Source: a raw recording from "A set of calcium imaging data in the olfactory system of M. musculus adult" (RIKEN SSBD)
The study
In vivo two-photon GCaMP imaging at several levels of the adult mouse olfactory system, from sensory neurons in the nose to mitral/tufted cells in the olfactory bulb. It compares activity during nasal airflow and during odors at several dilutions.

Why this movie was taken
It is one trial of a concentration series that also includes benzaldehyde dilutions and a no-odor blank, so that responses can be compared across odors and doses. The mouse is living and tracheotomized, with artificial sniffing (one cycle per 0.6 s, inferred). The odor is valeraldehyde 1:300, inferred from the file label. GCaMP3 (brighter when calcium rises) reports mitral/tufted cells, probably their dendrites in glomeruli (inferred). Both panels show the same 509 x 24 µm strip, 0.66 µm per displayed pixel. Top: gray fluorescence, lightly smoothed. Bottom: dF/F against the mean of 48-53 s, blurred by 4 µm; black is no change, red +30%, yellow +80%, white +150% or more, blue -25%, cyan -50%. The 207 frames are 0.106 s apart, each the mean of 3 scans, from 48.0 to 69.8 s of a 73 s recording. Odor onset is estimated at about 55 s; it was not recorded, and its end is unknown. Motion and bleaching are not corrected.

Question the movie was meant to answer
Does mitral/tufted calcium signal change during the valeraldehyde trial and, if so, where in the strip, when and in which direction?

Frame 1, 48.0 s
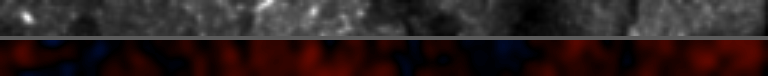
The strip crosses a living olfactory bulb, where mitral and tufted cells, the bulb's output neurons, carry GCaMP3. The granular, brighter patches separated by darker gaps are probably their dendritic tufts packed into glomeruli, with the gaps holding unlabelled periglomerular cells, glia or vessels. From other work, each glomerulus gathers axons from sensory neurons expressing one receptor type. Those axons release glutamate onto the tufts, and depolarization opens calcium channels and NMDA receptors, so GCaMP brightens. Periglomerular and granule cells inhibit the same neurons, so an odor can also lower their calcium. Because air is drawn through the nose every 0.6 s or so, and many sensory neurons also respond to airflow itself, the tufts may receive rhythmic input without odor. The trial asks which patches valeraldehyde will excite or suppress on top of that.

About 7 s before the estimated odor onset, the neurons are at rest but not silent. Calcium signal sits modestly above the 48–53 s mean across much of the strip, most clearly in the granular patches, and slightly below it in a few gaps. A shared rise this small could be one sniff's airflow input, spontaneous firing, slight motion or early bleaching; a single frame cannot separate them.

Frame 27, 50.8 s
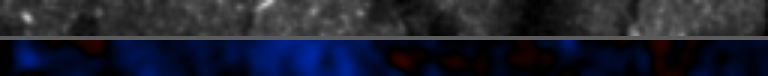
Before any odor, the mitral and tufted cell tufts already follow the artificial sniff. Calcium signal in the central patch swings about 10% either side of its mean every 0.6 s or so, with highs near 48.6, 49.3, 49.8 and 50.4 s and a low at 50.8 s. The granular, near-end and pre-gap tufts swing by 3–6% nearly in step, within 0.1 s of it. In other work, airflow alone paces receptor neurons, partly through mechanosensation (PMC7378796). The no-odor blank shows a rhythm of the same period and similar size, and the tissue shifts only about 0.1 µm sideways with it, so airflow-driven input fits better than movement, though pump-locked motion in depth cannot be excluded. Recovery within every cycle argues against bleaching as the cause of the first frame's shared rise.

The tufts beyond a narrow dark gap behave differently. Their sniff rhythm is weak, and they stay at or up to 11% above their mean until 49.3 s while the rest of the strip rises and falls, probably from slow spontaneous activity in a glomerulus with its own receptor input. An odor response will have to be larger or longer-lasting than these swings.

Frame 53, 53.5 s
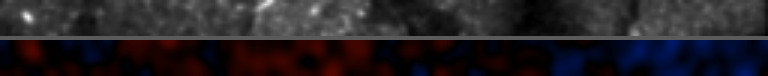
The mitral and tufted tufts keep pulsing with each sniff, still before the estimated odor onset. Central highs come near 51.1, 51.6, 52.2, 52.9 and 53.4–53.5 s, about 0.6 s apart, at +6–10% with lows of about -8 to -12% between them. The swing neither grows nor drifts, as expected if a steady airflow stimulus drives the receptor neurons at each inhalation and the indicator recovers before the next.

The tufts beyond the narrow dark gap behave differently. They are about 8% above their mean at 51.1 s, fall to -6% by 51.4 s and stay mostly 5–10% below until 53.5 s, through several central highs and lows. A slow, aperiodic change confined to one side of a sharp border strengthens the idea of a separate glomerular input with spontaneous activity of its own; the same tufts wander slowly in the no-odor blank too. Slow drift could contribute. All changes remain modest, with no sustained excitation.

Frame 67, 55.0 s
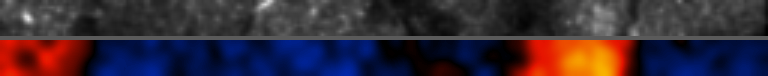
Valeraldehyde has probably reached the nose: mitral and tufted cells in two separate patches are now strongly excited. The tufts just before the narrow dark gap begin first, already about 5% up at 54.9 s when the other labelled patches are in a sniff trough, and reach roughly +50–60% by 55.0 s. Those at the opposite end go from just below rest to about +20–30%. Receptor neurons tuned to this odor are probably releasing glutamate there, so calcium enters the dendrites.

The response respects glomerular borders. It stops at the narrow gap. The tufts beyond it and the central patch sit about 7–10% below their mean, no deeper than their ordinary troughs, so this is not evidence of inhibition. In the near-end patch the surrounding tufts brighten more than the compact bright spot, which argues against a focus shift.

Up to this moment the strip had kept its resting pattern: the fall, rise and fall between 53.5 and 54.3 s is one sniff cycle at the usual size, and a similar one follows at 54.7 s. The new rise is several times larger and confined to two patches. In the no-odor blank nothing comparable occurs at this time.

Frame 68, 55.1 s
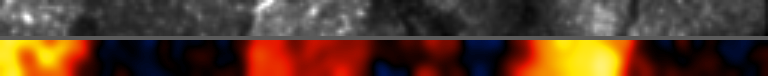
Valeraldehyde now recruits a third group of mitral and tufted cells: the central patch was late rather than unresponsive. In about 0.1 s its tufts go from a sniff trough of about -10% to roughly +20–35%, strongest along the border facing the near end. Meanwhile the first two patches climb to about +45–90% at the near end and +60–100% before the narrow gap, so calcium is still entering faster than it is cleared. In the poorly labelled tissue between the central patch and the gap, two small structures also begin to brighten.

The granular tissue and the tufts beyond the gap only return to around their mean, which is what the ordinary airflow rhythm would do at this point in the cycle. The central jump is much larger and keeps sharp, glomerulus-like borders. Its roughly one-frame lag probably reflects receptor neurons less sensitive to this odor, which reach threshold later as it builds up, or stronger early inhibition; in other mice, glomeruli that respond later also respond more weakly (PMC12236928). One trial cannot separate these. Whether the response persists or follows sniffs remains open.

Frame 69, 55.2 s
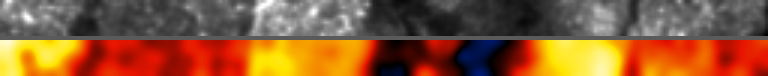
Valeraldehyde now excites mitral and tufted cells along most of the strip, so the response stopping at the narrow gap at 55.0 s reflected timing, not a lack of sensitivity. In about 0.1 s the tufts beyond the gap go from near rest to roughly +25–50%, and the granular tissue between the near-end and central patches rises to about +20–35%. The central tufts climb to +55–80%, still strongest along their near-end border, while the two earliest patches keep gaining more slowly, to about +85–95% on average.

The poorly labelled tissue between the central patch and the tufts before the gap is mixed. Two small structures in it brighten, while the dim tissue nearer the tufts before the gap stays at or slightly below baseline. That argues against a uniform brightness change and against movement of the whole field. The staggered recruitment probably reflects progressively less sensitive receptor inputs crossing threshold as this fairly concentrated odor builds up. Excitation spreading between glomeruli, or out-of-focus dendrites, could contribute to the weaker, later rises.

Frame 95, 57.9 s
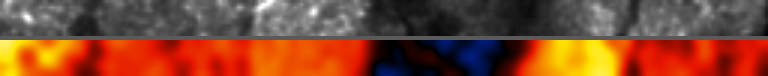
Mitral and tufted cells hold their valeraldehyde response for nearly 3 s, and from the second sniff it pulses at the sniff rhythm. By 55.7 s almost all labelled tufts have climbed to roughly +80–110% on average. The central tufts then peak near 55.7, 56.4, 57.0 and 57.5 s, at about +100% falling to +85%, and drop to +40–50% in between. The 0.6 s spacing means each inhalation renews receptor input before calcium has cleared.

The near-end tufts pulse with the central ones, slightly ahead. The tufts before the narrow gap are high when the central patch is low, near 56.0, 56.7, 57.2 and 57.8 s, although the two swung almost together before the odor. A glomerulus-specific shift in sniff timing during odor fits this better than movement. The tufts beyond the gap follow the central rhythm but fade fastest, from about +110% at 55.8 s to +30% by 57.9 s.

The two small structures in the poorly labelled tissue reach about +45% and return to baseline by 57.5–57.8 s. The dim tissue nearer the tufts before the gap loses its resting sniff pulse and slips about 5–6% below baseline, so mild suppression or lost airflow drive is likely there.

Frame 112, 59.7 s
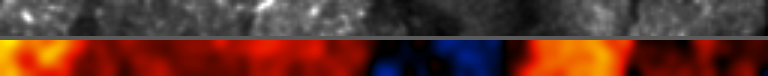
The mitral and tufted cells keep pulsing at the artificial sniff rhythm while their response fades. The central tufts peak near 58.2, 58.8 and 59.4 s, about 0.6 s apart. The tufts before the narrow gap do nearly the opposite, low at those times and high at 58.5, 59.1 and 59.75 s. Before the odor these patches pulsed almost in step, so odor input has probably shifted their timing within the sniff by different amounts. Falls such as the central one from about +75% to +35% in 0.3 s are within reach of the indicator, whose half-decay was about 0.2 s in cortical neurons (PMC3465963), so movement is not needed to explain them.

The central peaks weaken from about +77% to +52%, and the tufts beyond the gap return close to rest by 59.75 s, while the near-end patch pulses between about +35% and +70%. Receptor adaptation, inhibition or falling odor could cause this uneven decline. The dim tissue nearer the tufts before the gap sits about 6–9% below baseline without its resting sniff pulse, which fits sustained suppression or loss of airflow-driven input better than a brief jolt.

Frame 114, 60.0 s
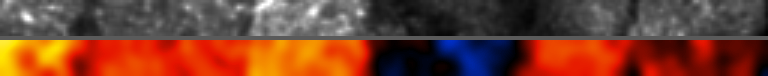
Another sniff has probably just renewed excitation of the central mitral and tufted tufts, so their fading response is still being driven rather than simply decaying. In about 0.2–0.3 s they climb from roughly +20% to +50%, and the granular tissue toward the near end rises from about +16% to +35%. This comes about 0.6 s after the 59.4 s peak, extending the sniff-locked rhythm by one cycle.

Calcium in the tufts before the narrow gap falls over the same interval, from about +52% to +37%. Receptor input arriving at different sniff phases would explain this. The bright central structures keep their positions, and opposite swings in neighbouring patches of about equal depth are hard to produce by a shared movement.

The near-end patch peaks slightly before the central one, near +60%. The tufts beyond the gap rise only slightly and late, from about +9% to +14%. The dim tissue nearer the tufts before the gap remains about 10% below baseline with almost no sniff pulse, as if its airflow-driven input were being withheld.

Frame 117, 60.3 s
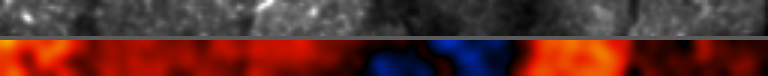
The central mitral and tufted tufts are now in the falling phase of the sniff cycle. Their calcium signal slips from about +50% at 60.0–60.1 s to +33% at 60.2 s, then to roughly +17% at 60.3 s, about 0.5 s after their last low. Receptor input has probably lapsed between sniffs, letting calcium be cleared. The fall halves the signal above its later floor in about 0.2–0.25 s, close to GCaMP3 half-decay in cortical neurons (PMC3465963), so clearance alone can explain its speed. It is deepest at the border with the poorly labelled tissue, where the excitation was weakest to begin with.

The tufts before the narrow gap reach their own low of about +29% at 60.1 s and rise to +43% by 60.3 s, so they are gaining calcium while the central tufts lose it.

The near-end patch falls first, from about +60% at 60.0 s to +33% at 60.2 s, completing one of its regular sniff pulses. The tufts beyond the gap brighten briefly to +18%, then sink to about +9%, following the central patch with a slight delay.

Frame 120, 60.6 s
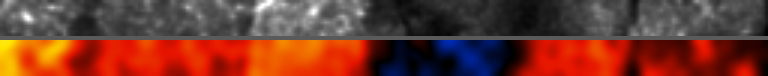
The next sniff has probably restored receptor input, and the mitral and tufted tufts respond patch by patch rather than together. The near-end tufts lead, rising from about +35% at 60.3 s to +52% by 60.4 s and peaking near +62% at 60.5 s. The central tufts stay at about +20% until 60.4 s, then reach about +42% by 60.6 s, 0.6 s after their last high. The tufts beyond the narrow gap follow last, from near rest to about +15%. This near-end, central, far-end order repeats the order of recruitment at odor onset, so input strength or receptor sensitivity may set each glomerulus's delay within a sniff.

The tufts before the gap peak at about +46% at 60.4 s, before all of these, then fall to +32% as those just across the gap brighten. They were also the first to be excited at 55.0 s, so their apparent opposition may be an earlier place in the same sequence; in a repeating rhythm, though, an early peak cannot be told from a very late one. Simple tissue tilt explains such a graded sequence poorly. The dim tissue nearer the tufts before the gap stays about 9–10% below baseline.

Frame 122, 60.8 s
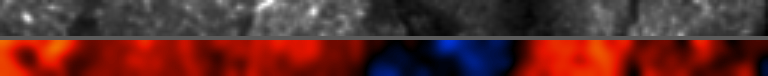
The sniff-driven excitation is lapsing again, and the mitral and tufted tufts lose signal in the order they gained it. Calcium signal in the near-end tufts falls first, from about +55% to +40% by 60.7 s and +30% by 60.8 s. The central tufts slip only to about +34% at 60.7 s, then drop to roughly +18%, level with their last low and still falling. An earlier start and earlier end fit receptor input reaching the near-end glomerulus sooner in each sniff.

The tufts before the narrow gap again differ, reaching their low of about +27% at 60.7 s and turning up to +34%, while those beyond it barely change, at about +12–15%.

The central drop is deepest beside the poorly labelled tissue, but that tissue itself does not sink further, so the fall belongs to the labelled dendrites. The compact near-end bright spot dims with its neighbours and keeps about +13%. Its speed matches earlier sniff troughs, so calcium clearance between inhalations is enough to explain it; brief local inhibition could add to it.

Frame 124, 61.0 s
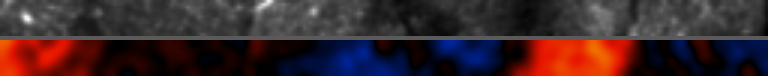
Excitation has shrunk back to the two mitral/tufted patches that valeraldehyde recruited first. Over 0.2 s the central tufts lose their remaining +18% and reach rest for the first time since onset, dipping about 10% below it beside the poorly labelled tissue. The granular tissue toward the near end also falls to about baseline, and the tufts beyond the narrow gap sink slightly below it. The near-end tufts keep about +25–30%, while those before the gap rise to about +40%.

This is more than another trough: the central fall continues past its usual low without turning up. Late-recruited patches dropping out first would fit odor or receptor drive falling below the threshold of less sensitive inputs. Odor delivery may be ending about now, since a small rise in the no-odor blank, probably from switching the air stream, also ends between about 61 and 61.7 s. The signal falls with a time constant of roughly 0.3 s, as in earlier troughs, so loss of input followed by calcium clearance is enough; inhibition could help. The next sniff will show whether drive has ended.

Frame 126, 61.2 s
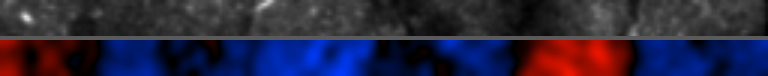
The central mitral and tufted tufts have probably missed a sniff: calcium should have peaked again near 61.2 s, 0.6 s after the last high, but instead falls from around rest to about 12–20% below it. Their odor-driven input has therefore probably collapsed or been overridden. The granular tissue toward the near end sinks to about -7% and the tufts beyond the narrow gap to about -10%. Both odor drive and the resting, airflow-driven pulse included in the baseline are missing, and losing that resting input would by itself lower GCaMP signal. In other work, falls in mitral/tufted calcium were nearly always matched by a fall in glutamate input (PMC8059884), though inhibition after excitation is also possible.

The near-end tufts fade to about +9%, and those before the gap reach a sniff low near +22%.

Poorly labelled tissue changes little, so the drop is concentrated in labelled dendrites. It continues the roughly 0.3 s decay of the preceding frames, which calcium clearance can produce; a focus shift is not needed but cannot be excluded from one frame. A lasting dip without sniff pulses would favor suppression.

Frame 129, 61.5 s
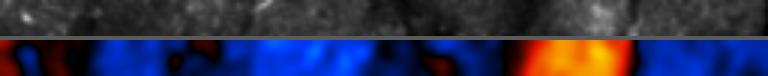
One group of mitral and tufted cells is strongly re-excited while its neighbours stay suppressed. The tufts before the narrow gap climb from about +22% to +43% at 61.3 s and +63% at 61.4 s, then slip to about +57%. This peak comes about 0.5 s after their last high and exceeds it by half, so a sniff has probably renewed their input and something now lets it drive them harder. Relief from inhibition as neighbouring patches fall silent, odor thinning below a saturating level, or an odor-offset response could each do this. Airflow has evidently not stopped, so the central patch's silence more likely reflects lost drive or inhibition.

The rise ends sharply at the gap, and the tufts beyond it stay at about -13 to -15%, so whole-field movement cannot explain it.

The central tufts remain about 20–23% below rest, deepening slightly, and have lost even the ±10% sniff pulse they showed before the odor. That favours real suppression of their input over a jolt or focus drift, which should have left a pulse. The near-end tufts fade further, to near rest, and their compact bright spot dips about 12% below baseline.

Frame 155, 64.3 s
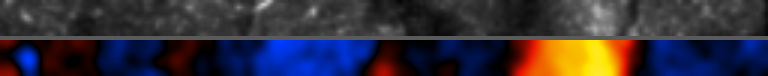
Mitral and tufted cells have settled into a split state: one patch is strongly driven at every sniff while its neighbors remain suppressed. The tufts before the narrow gap peak at about +76–87% near 62.0, 62.6, 63.2 and 63.8 s and fall to about +43–46% between, so receptor input is renewed every 0.6 s and its mean strength even rises until about 63.2 s. That suggests a sensitive receptor type still driven by persisting or lingering odor, although a long offset response remains possible.

The central tufts hold about 22–26% below rest until 63.5 s. Their resting sniff pulse of ±9% has shrunk to about ±1%, although airflow plainly still drives the patch before the gap. Loss of receptor input, after-inhibition, or inhibition recruited by the active patch could maintain this; slow focus drift alone would not remove the rhythm. Recovery begins late and unevenly: by 64.3 s the granular tissue is near rest, the tufts beyond the gap are at about -8%, and the central patch is at about -17%, with small pulses returning.

The near-end tufts also pulse weakly, between about -5% and +20%, and fade from 63.2 s. Only their bright spot stays well below baseline, so a slight local focus change probably contributes there.

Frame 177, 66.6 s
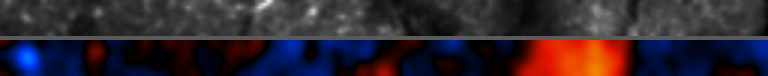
The suppressed mitral and tufted cells are slowly regaining their resting calcium and their sniff rhythm, while the tufts before the narrow gap are still driven at each sniff. Those tufts peak at 64.4, 65.0, 65.6 and 66.2 s, about 0.6 s apart. Their peaks decline slightly, from about +78% to +65%, and their lows from about +41% to +27%. Renewed receptor input that is slowly waning, perhaps from lingering odor, fits better than a single fading offset rebound.

The central tufts recover from about -20% to roughly -5% by 66.6 s, with sniff pulses of about ±4% riding on the rise. Tissue toward the near end reaches rest, and that beyond the gap about -4%. Recovery of level together with rhythm fits returning airflow-driven input, possibly as inhibition wanes. The central highs now come about 0.1 s before those of the tufts before the gap, so the two patches are again nearly in step, as they were before the odor.

The near-end tufts slip to about 5–10% below rest. Their bright spot stays at about -25 to -30%, a local change that may be slight focus drift.

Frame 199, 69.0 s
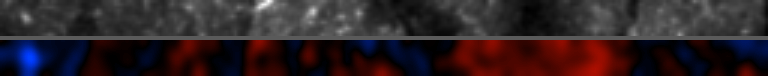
The last strongly driven mitral and tufted tufts, those before the narrow gap, are slowly losing their excitation, about 14 s after the estimated odor onset. They still pulse at every sniff, about 0.6 s apart, but their peaks decline from about +64% at 66.8 s to +50% at 68.6 s and their lows from +27% to +14% at 69.0 s. Each inhalation therefore still brings input, but less of it, as lingering odor clears or receptors adapt.

The central tufts pulse around a rising level, with lows of about -13% at 67.05 s and -13 to -9% later, and highs reaching rest by 67.3 s and about +6% by 68.4 s. Tissue beyond the gap also returns close to rest. Suppression is lifting, and the airflow rhythm comes back with it.

The dim tissue nearer the tufts before the gap, below baseline since the odor response, also recovers: it now pulses up to about +8–13% near 67.2, 67.7, 68.3 and 69.0 s. Those highs fall in the lows of the tufts before the gap, but this tissue has simply regained its resting sniff phase, so returning airflow input explains it without movement. The near-end bright spot stays at about -23%, probably from local focus drift.

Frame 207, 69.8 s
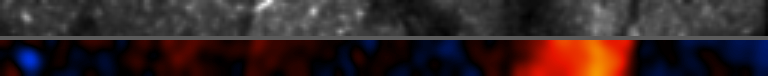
The last driven mitral and tufted tufts, those before the narrow gap, are still excited at each sniff as the movie ends, nearly 15 s after the estimated odor onset. Their calcium signal climbs from about +14% at 69.0 s to +43% at 69.2 s, falls to +12% at 69.6 s and is back at about +39% by 69.8 s. Highs about 0.6 s apart match the sniff cycle, so input continues, while peaks about half of the earlier +75–87% suggest waning drive, perhaps lingering odor on a sensitive receptor type.

The central tufts also pulse, to about +11–12% at 69.1 and 69.6 s and -6% at 69.4 s, leading by 0.1–0.2 s. That swing approaches the one they showed before the odor, so their suppression has lifted and airflow-driven input has returned.

Tufts beyond the gap stay near or slightly below rest, which argues against a shared brightness change. In the no-odor blank the tufts before the gap pulse by only about 6% around rest at this time, so most of their remaining excitation follows the odor trial rather than airflow alone.

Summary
Mitral and tufted cells receive glutamate from receptor neurons in glomeruli, probably one receptor type per glomerulus, while local interneurons inhibit them. GCaMP3 reports the resulting calcium. From 48 to 54.8 s most tufts pulsed with each 0.6 s sniff, by about ±10% in the central patch, as they also did in a no-odor blank, so airflow alone probably drives them. At 55.0 s the near-end tufts and those before the narrow gap were strongly excited. The central patch followed at 55.1 s, and the tufts beyond the gap and the granular tissue by 55.2 s, reaching roughly +80–110% on average by 55.7–55.8 s. The response then pulsed at every sniff, with different patches peaking at different phases, and faded. Near 61 s most patches fell within about half a second. The central tufts settled 20–26% below rest and lost their airflow pulse, then slowly regained both by 69 s. Only the tufts before the gap stayed strongly driven: their peaks grew again to about +87% at 63.2 s, and they still pulsed to about +40% at 69.8 s. Movement plays at most a small part.

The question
Yes, calcium signal changes in both directions, and where it does so depends on the patch. It rises at 55.0–55.2 s in nearly all labelled tufts and in two small structures of the poorly labelled tissue, while the dim tissue next to the tufts before the gap does not rise and slips 5–10% below baseline from about 57 s. Excitation fades unevenly until about 61 s. By 61.5 s the central tufts, granular tissue and tufts beyond the gap are below rest, while those before the gap remain excited to the end. The decrease is probably real, because the resting sniff rhythm disappears with it and returns as it lifts; lost receptor input and inhibition remain alternatives. In the blank, some tufts also rise by about 10–30% between 55.5 and 61 s, probably from the air switch or odor traces, but they do so later and far more weakly and show no comparable central fall. The large response is therefore very probably odor-driven, although onset is estimated and this is a single trial at this dose.

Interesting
1. Neighbouring glomeruli part ways after 61 s: one is re-excited while others fall below rest and lose their airflow rhythm. Lost receptor input, lateral inhibition or after-inhibition could explain this. Work imaging glutamate and calcium together found suppression mostly inherited from reduced glutamate input (PMC8059884). I am confident in the split and fairly confident in suppression. Imaging glutamate release onto the same tufts, then local GABA receptor block, would separate the causes.

2. The central tufts and those before the gap pulse almost in step at rest, nearly out of phase during odor (55.6–61 s), and nearly in step again late. The order of peaks within a sniff can be read as the order of recruitment at onset: before the gap, near end, central, beyond the gap. Odor may thus set each glomerulus's sniff phase by input strength. Confidence in the phase shift is good; whether the first patch truly leads or lags by a third of a second is open. Recording sniff pressure, faster scanning and changing sniff rate would settle it.

3. The first-recruited patches keep their excitation longest, although only the one before the gap stays strong. More sensitive receptors could explain both early onset and persistence, with lingering odor after delivery ends. In the benzaldehyde trials the same tufts stay driven after 61 s at 1:100 but not at 1:900, which fits lingering odor at high dose. An offset response remains an alternative. Confidence is moderate; odor-concentration recordings and imaging of receptor axons would test it.

